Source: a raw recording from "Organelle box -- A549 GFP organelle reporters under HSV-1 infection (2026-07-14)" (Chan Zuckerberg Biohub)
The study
Live A549 human lung adenocarcinoma cells, each well carrying one GFP-tagged organelle marker (six in the experiment), are filmed uninfected or with mCherry-tagged herpes simplex virus 1 (HSV-1) at MOI 3, on a spinning-disk confocal.

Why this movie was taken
It is one of 32 infected fields (wells C5, D5) with this marker; 18 uninfected fields (wells A5, B5) are the controls. It was not chosen for what it shows and may be uneventful. Top left: GFP-tagged PNPLA2, a marker for lipid droplets, as a maximum projection that may not span the cells' whole depth. Top right: label-free phase, one plane. Bottom left: the virus's mCherry, which fills infected cells, one plane. Bottom right: Hoechst (DNA), one plane. Six frames, at 0, 3, 6, 9, 12 and 15 h after virus was added; cells can move, divide or detach unseen between them. 0.351 µm per pixel. Fluorescence has fixed contrast and gamma 0.7, and the brightest parts can saturate. Bleaching, drift and focus are uncorrected. Fields of one well may overlap.

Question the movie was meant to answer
Do the PNPLA2-GFP signal, cell shape, nuclei and viral mCherry change over 15 h after virus is added, and if so when and in which cells?

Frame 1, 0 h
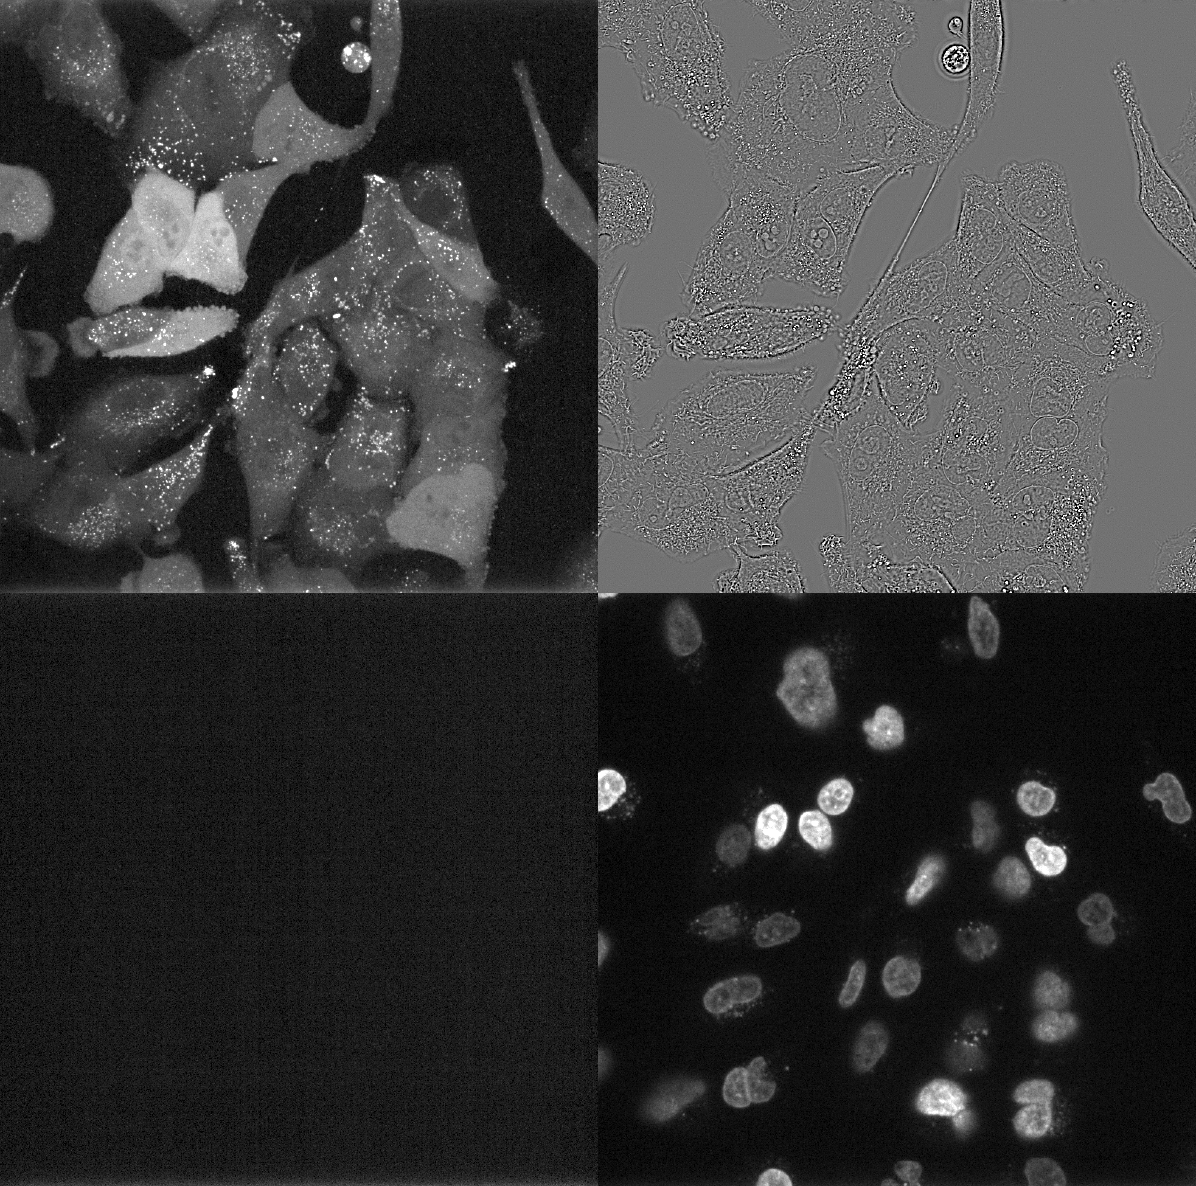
These A549 cells are lung adenocarcinoma cells that store neutral fat in lipid droplets. PNPLA2 (ATGL) is the lipase that starts triglyceride breakdown. It docks on droplet surfaces, where cofactors set its activity, and the released fatty acids can feed mitochondria or membrane synthesis. The GFP tag therefore reports where the enzyme sits, not how fast it works. HSV-1 will deliver its DNA to the nucleus, take over transcription and replicate there; at MOI 3, most cells should receive virus if the titre holds for this line. The experiment asks whether infection changes the enzyme's droplet pool as cells and nuclei remodel.

At 0 h the cells show no sign of infection: mCherry is at background, as expected before viral genes are expressed. Most cells are flat and spread in islands, with intact, mostly oval nuclei and visible nucleoli; a few nuclei are lobed or closely paired. One small round body near the top is probably a dying or detached cell. PNPLA2 marks scattered puncta, probably droplets, in most cells, over a diffuse pool that varies widely between neighbours. In the brightest cluster the diffuse signal extends over the nuclei and spares the nucleoli, probably because high expression exceeds the available droplet surface. Such uneven expression makes each cell its own best baseline.

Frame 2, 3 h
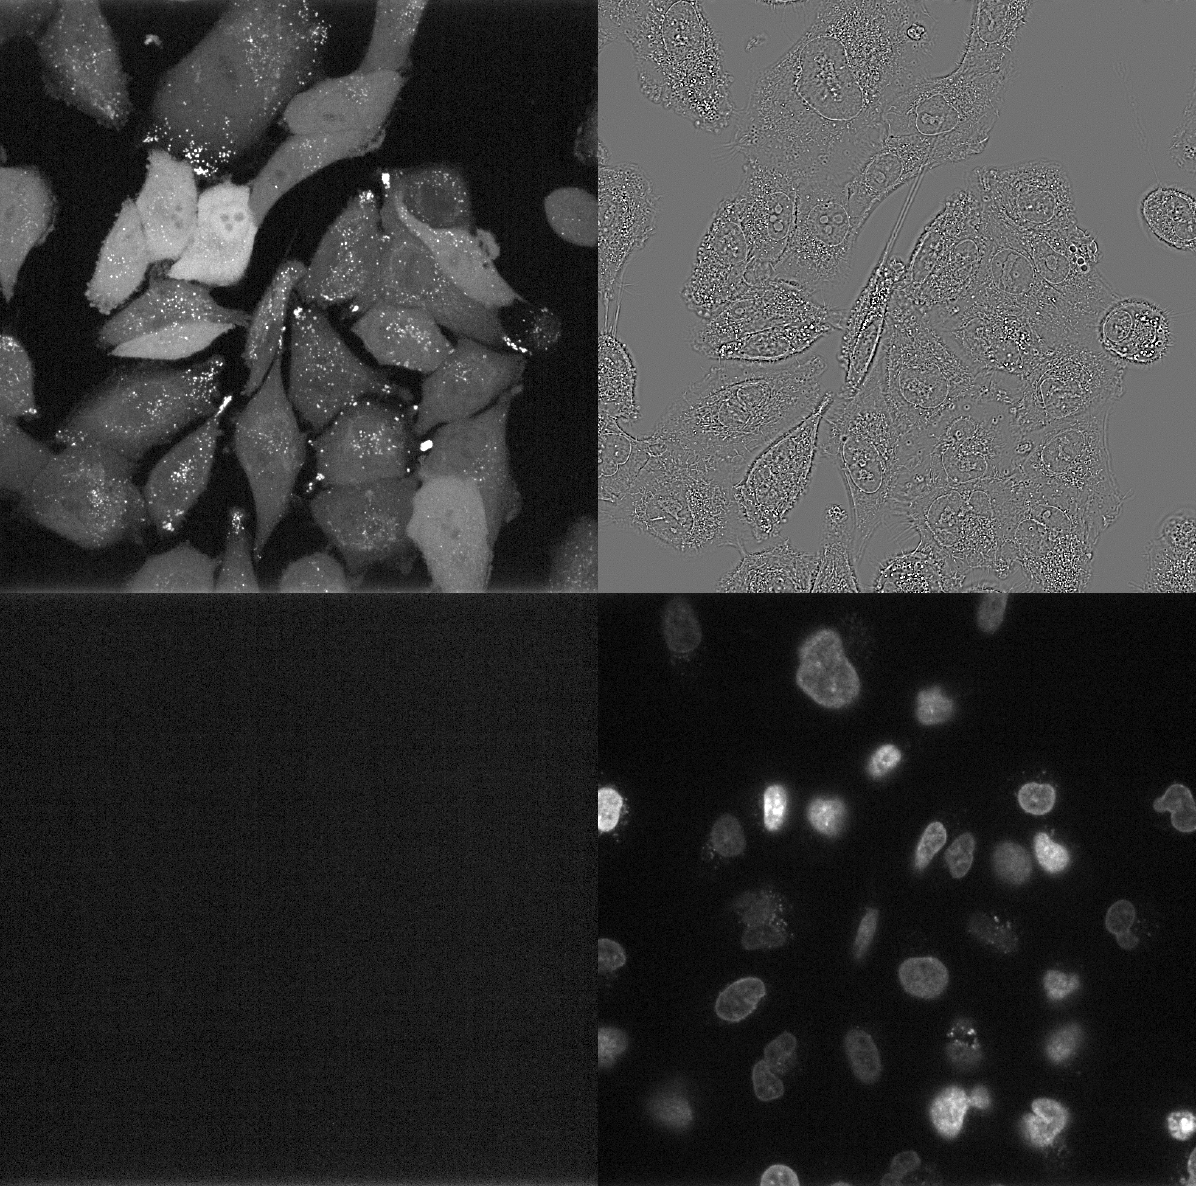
Infection is still not detectable: mCherry stays at background in every cell. At 3 h virus may already have entered and begun early transcription, but too little mCherry may have been made or matured to see, so this does not show which cells are infected.

The cells have nevertheless changed shape. Gaps open within the large island, several members become narrower or spindle-shaped, the elongated cell at its right is now compact and oval, and a cell at the island's edge has rounded. Loss of adhesion and actomyosin contraction probably drive this. In three uninfected fields the cells instead spread over 7-14% more area in these 3 h, while here and in two other infected fields they lose 2-16%. Ordinary motility is therefore a poor explanation, and exposure to the inoculum a better one, though its virus and its other components cannot be told apart.

PNPLA2 still marks puncta over a diffuse pool, with more bright clumps at cell tips and borders. Retraction may be gathering droplets there; it need not mean more recruitment or lipolysis. Bright puncta are fewer overall, but they thin out in uninfected cells too, so that is not an effect of infection. Most nuclei remain intact; many look dimmer and blurred with Hoechst, as focus could explain.

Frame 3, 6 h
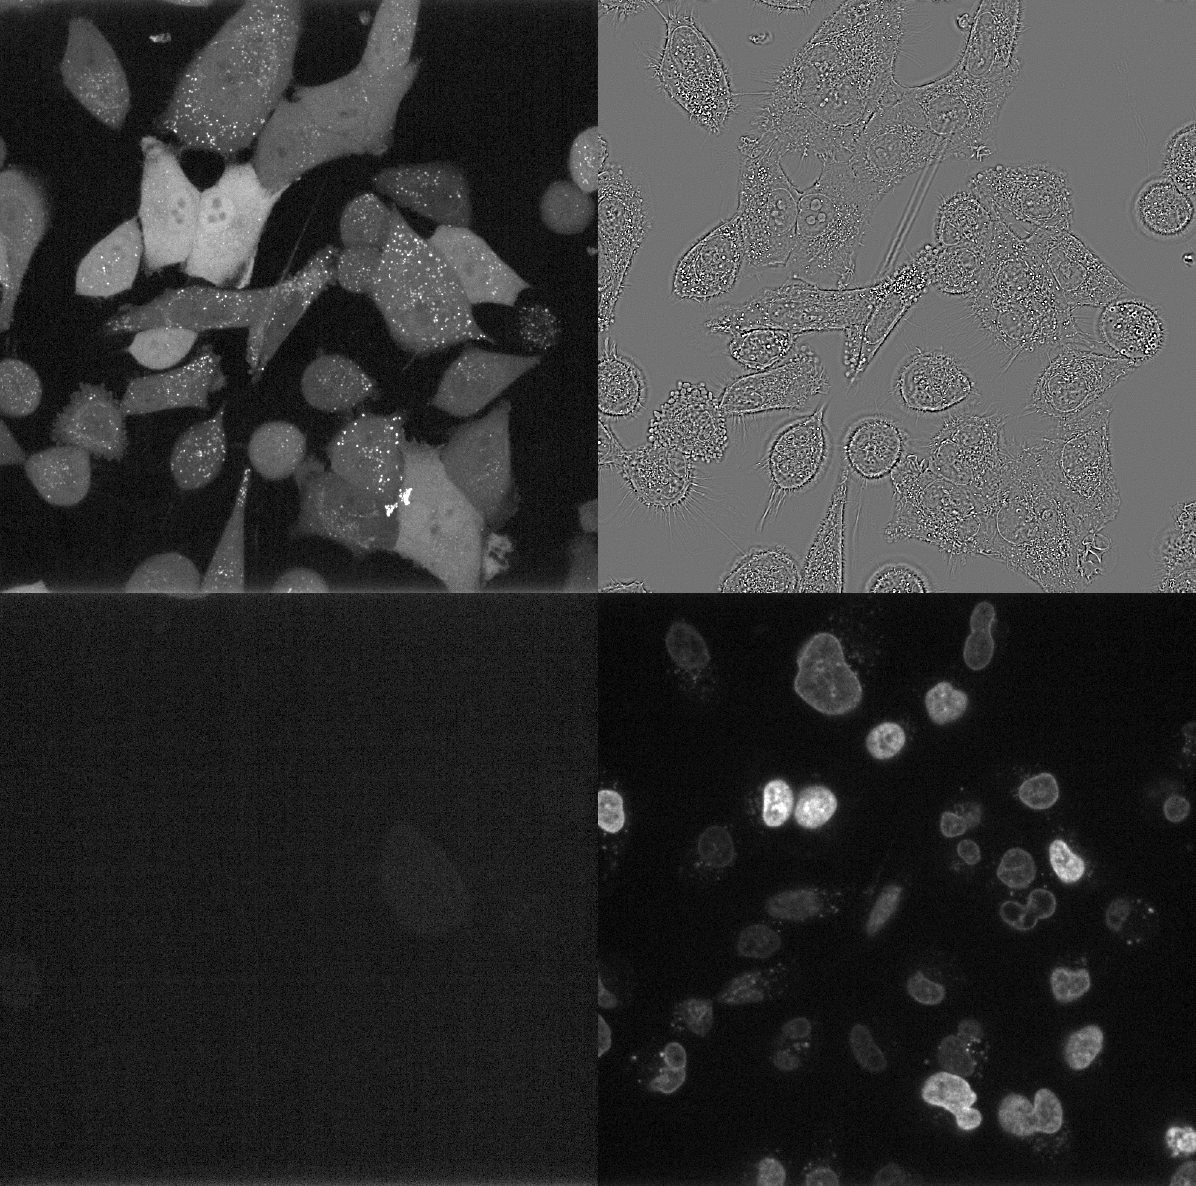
Viral gene expression becomes detectable in the first cells: mCherry rises just above background in the large, still-spread cell on the right of the broken-up island, slightly less in a rounded cell at the left edge, and probably in a rounded cell at the right edge. Other cells may be infected but below detection. The large cell carries many bright PNPLA2 puncta and several nuclear profiles beneath it, so fusion, multinucleation or overlap are all possible. The lower of these nuclei are already hollow, with Hoechst at the rim, as HSV-1 replication compartments are known to cause; most other nuclei stay filled.

Cell contacts loosen further, and several neighbours round up, leaving thin retraction fibres, and a cell at lower left blebs over its whole surface. The area covered by cells is down by about a fifth since 0 h, while uninfected cells keep spreading, so the retraction goes with exposure to virus. The rounded cells in the lower middle keep smooth-edged nuclei without condensed chromosomes, so mitosis does not explain them. Most lack visible mCherry, so rounding may precede detectable expression or need no expression in that cell.

PNPLA2 clumps at many cell tips have dispersed, weakening the idea of lasting accumulation there; one large clump remains low in the island. The brightest pair stays spread, with nucleoli intact. Nuclei look sharper than at 3 h, so focus explains the blur, but most have not regained their Hoechst brightness.

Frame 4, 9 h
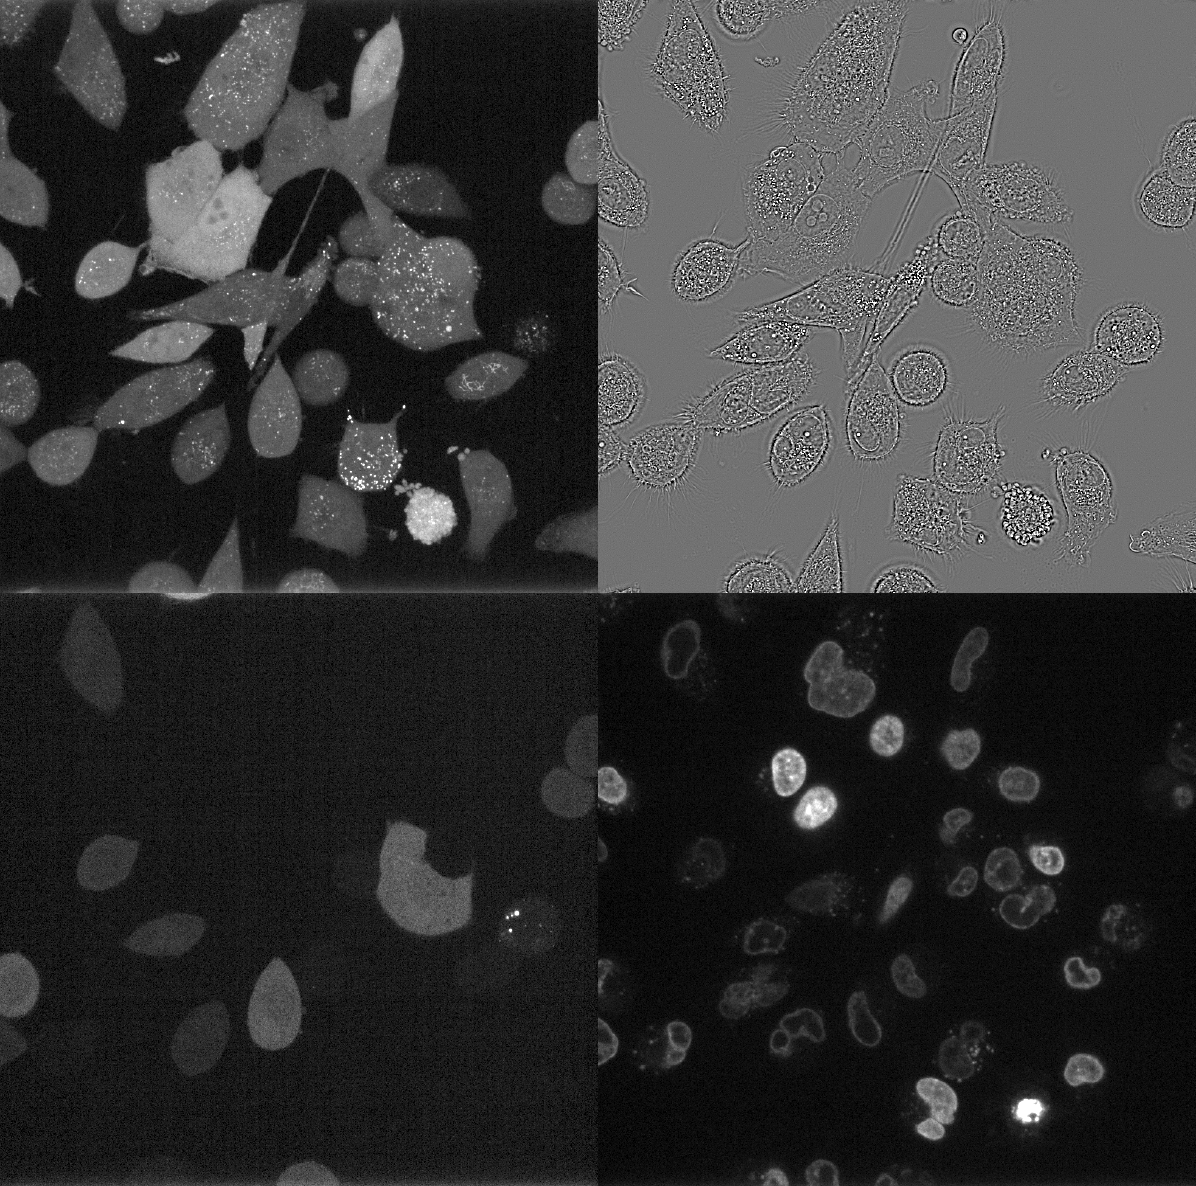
Viral gene expression has become widespread but uneven: mCherry now clearly marks about a dozen cells and barely marks about five more. Differing viral dose, entry time or cell state could explain the stagger. The large cell brightens strongly, but a dark neighbour indents it with a sharp mCherry border, so those two cells have not fused. One rounded cell in the lower middle becomes a teardrop and turns strongly positive; the rounded cell above it and one beside the large cell are only just positive. All three were round and dark at 6 h, so rounding came before detectable expression in them. The cell that rounded early at the island's edge is positive too, with bright mCherry spots, possibly lysosomes.

Hollow nuclei with Hoechst at the rim, at first seen only in the large cell, now appear in several positive cells, including the teardrop and the one at upper left. Growth of HSV-1 replication compartments displaces chromatin to the nuclear edge (PMC6832731), though focal plane matters. At lower left the blebbing cell and its neighbour give way to one elongated cell with two groups of nuclear profiles; fusion, overlap or regained spreading could explain it.

In the lower group, the bright, diffuse cell has probably died by apoptosis, blebbing around condensed DNA without visible mCherry. PNPLA2 shows no uniform infected pattern: the large cell keeps its puncta, while a barely positive cell at lower right now shows curved strands, perhaps droplet chains or membrane.

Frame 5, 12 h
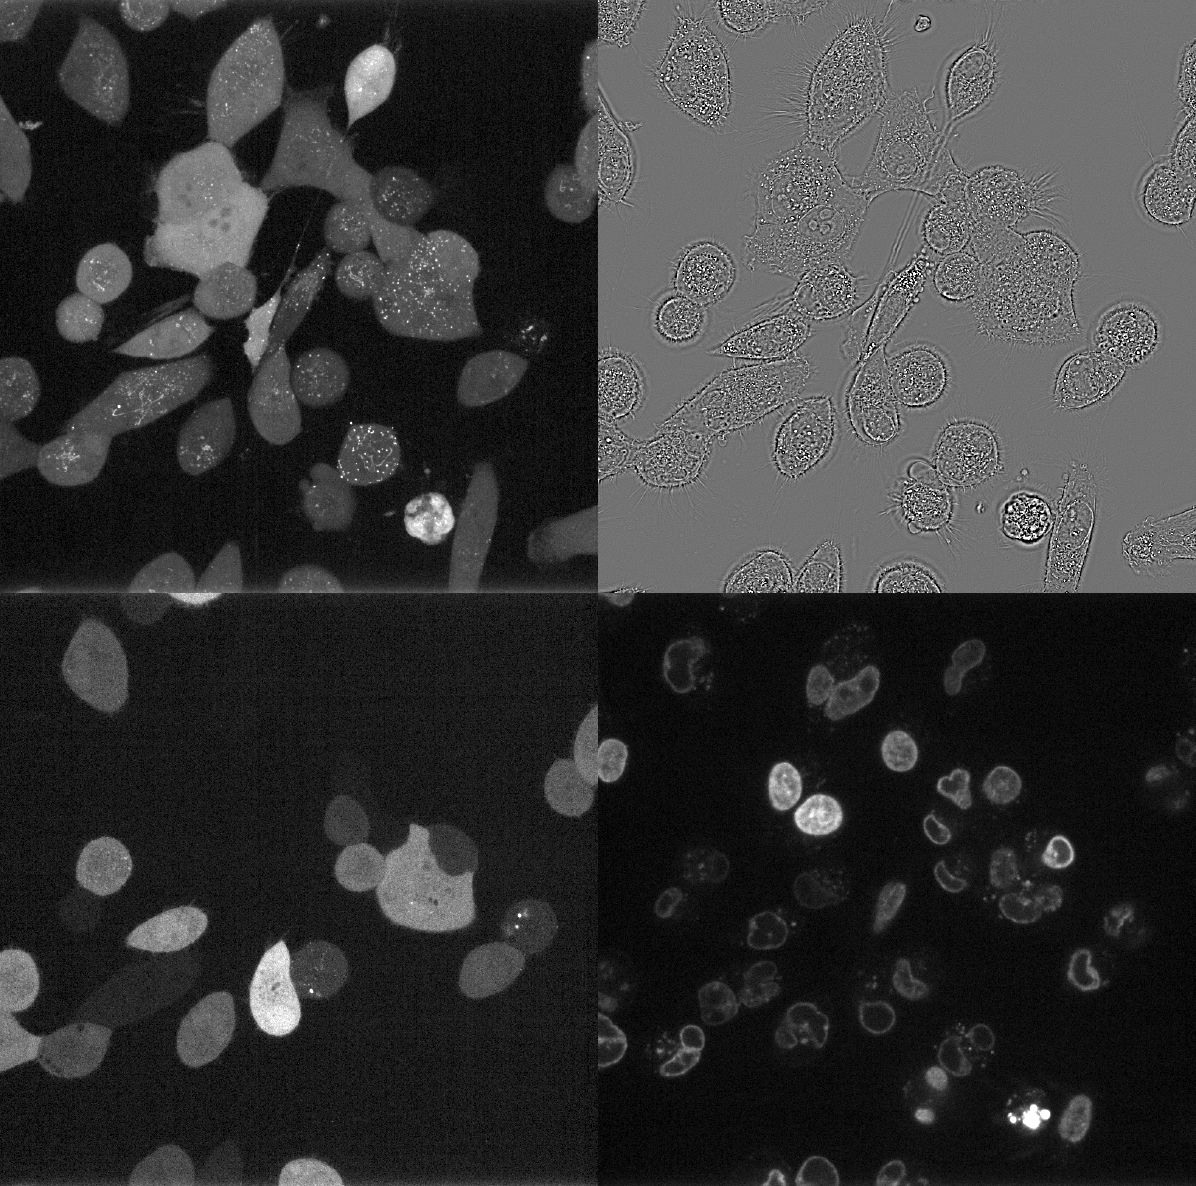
Viral gene expression both spreads and intensifies: about two dozen cells now show mCherry, and the teardrop cell is brightest. The large cell's once-dark neighbour turns weakly positive behind a still-sharp border, so it probably expressed later rather than by fusing. The round cell beside the teardrop and one beside the large cell, barely positive at 9 h, brighten about tenfold, and a second round cell beside the large one appears; it too was round before its mCherry was detectable.

Nuclear remodelling accompanies much of this: the teardrop, the large cell's neighbour and the small round cells have Hoechst rims or crescents, consistent with replication compartments displacing chromatin. The dark bright-PNPLA2 pair keeps filled nuclei, nucleoli and a spread shape, so it may be uninfected or delayed. Cytoplasmic changes also appear: a positive cell at lower left has small mCherry-excluding vacuoles, and the round cell beside the teardrop gains bright mCherry spots.

The apoptotic cell's DNA has broken into dense spheres, supporting that reading; a nearby mCherry-dark cell shrinks, with compact DNA bodies, and may be dying too. PNPLA2 still shows no common response: the large cell keeps puncta and the lower-right cell loses its curved strands as mCherry rises, but strands appear in the newly positive elongated cell at lower left and in a round positive cell beside the large one. The arrangement is transient and not confined to the first sign of mCherry.

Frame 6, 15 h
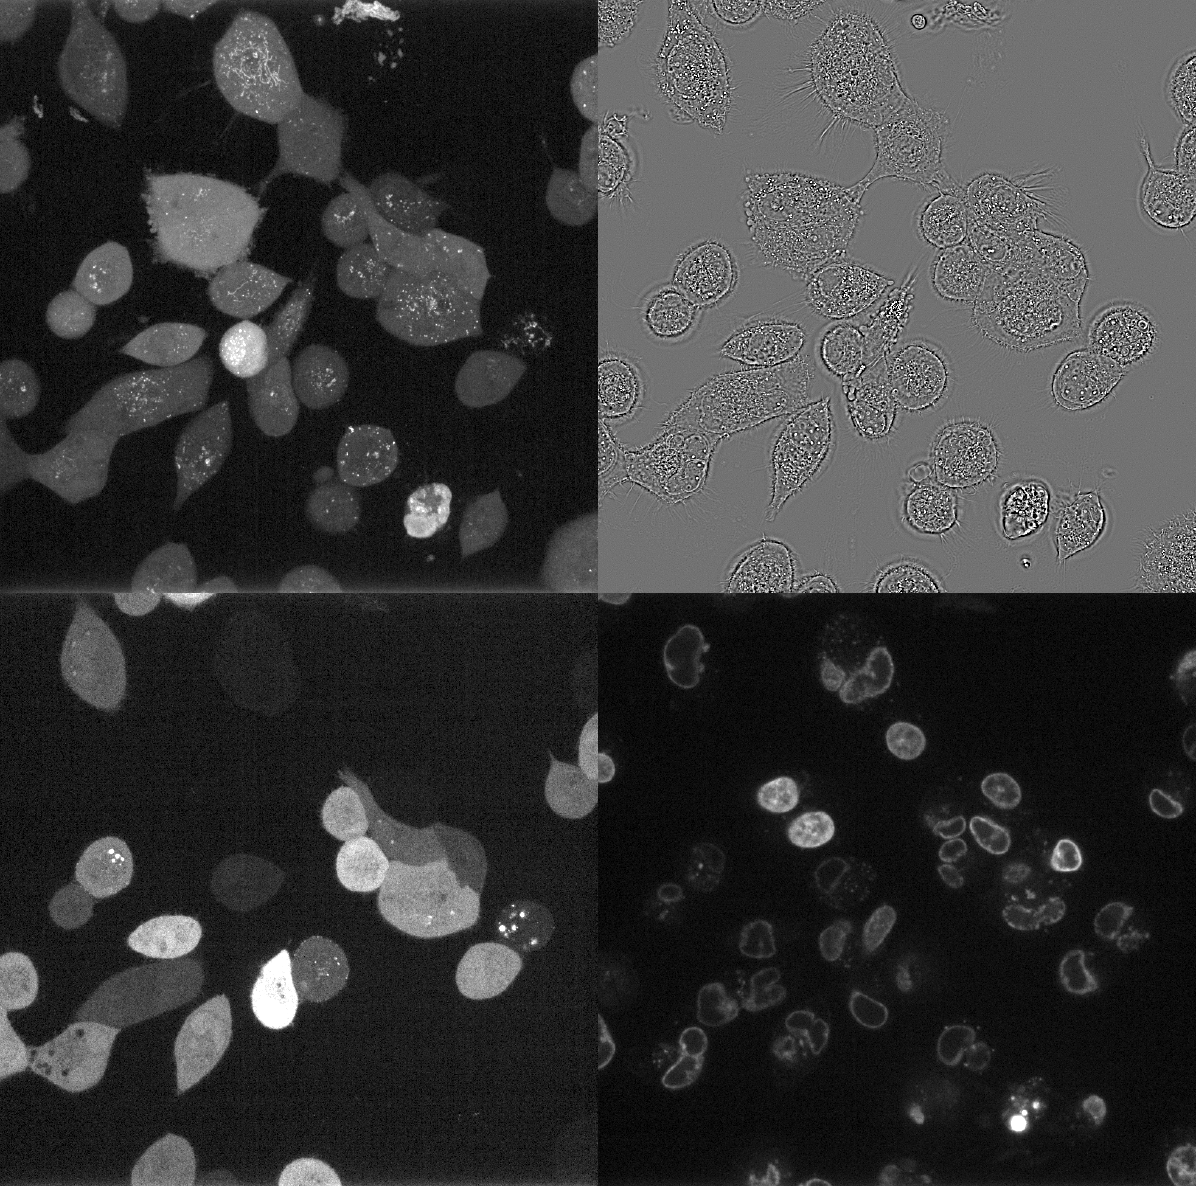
Infection keeps advancing: mCherry brightens in most positive cells and first appears, weakly, in the upper spread cell and the cell below the bright-PNPLA2 pair. That lower cell's Hoechst was already rim-like at 12 h, so probable replication compartments preceded detectable mCherry. A punctate round cell in the lower group also has a strongly hollow nucleus without visible mCherry. A wedge-shaped cell beside the large one becomes clearly positive. Stepped mCherry borders among the three still argue against full fusion.

As the upper cell turns positive, its scattered PNPLA2 puncta give way to a curved network. Strands accompanied weak mCherry in the lower-right cell at 9 h and the elongated one at 12 h, but a round cell had them when well positive, so they are not tied to one stage; droplets may have realigned along cytoskeleton, or enzyme may sit on membranes. In the large cell many puncta now gather near the centre.

Damage grows too: the vacuoles in the lower-left positive cell enlarge, and mCherry spots, possibly lysosomes, increase in several cells. The bright pair contracts but remains mCherry-dark with filled nuclei. A bright-PNPLA2, mCherry-dark cell near the top, rounding at 12 h, is gone and has probably detached or moved away. A bright round cell without clear mCherry lies beside the teardrop; it may be the ragged cell seen there at 12 h, or one that moved in.

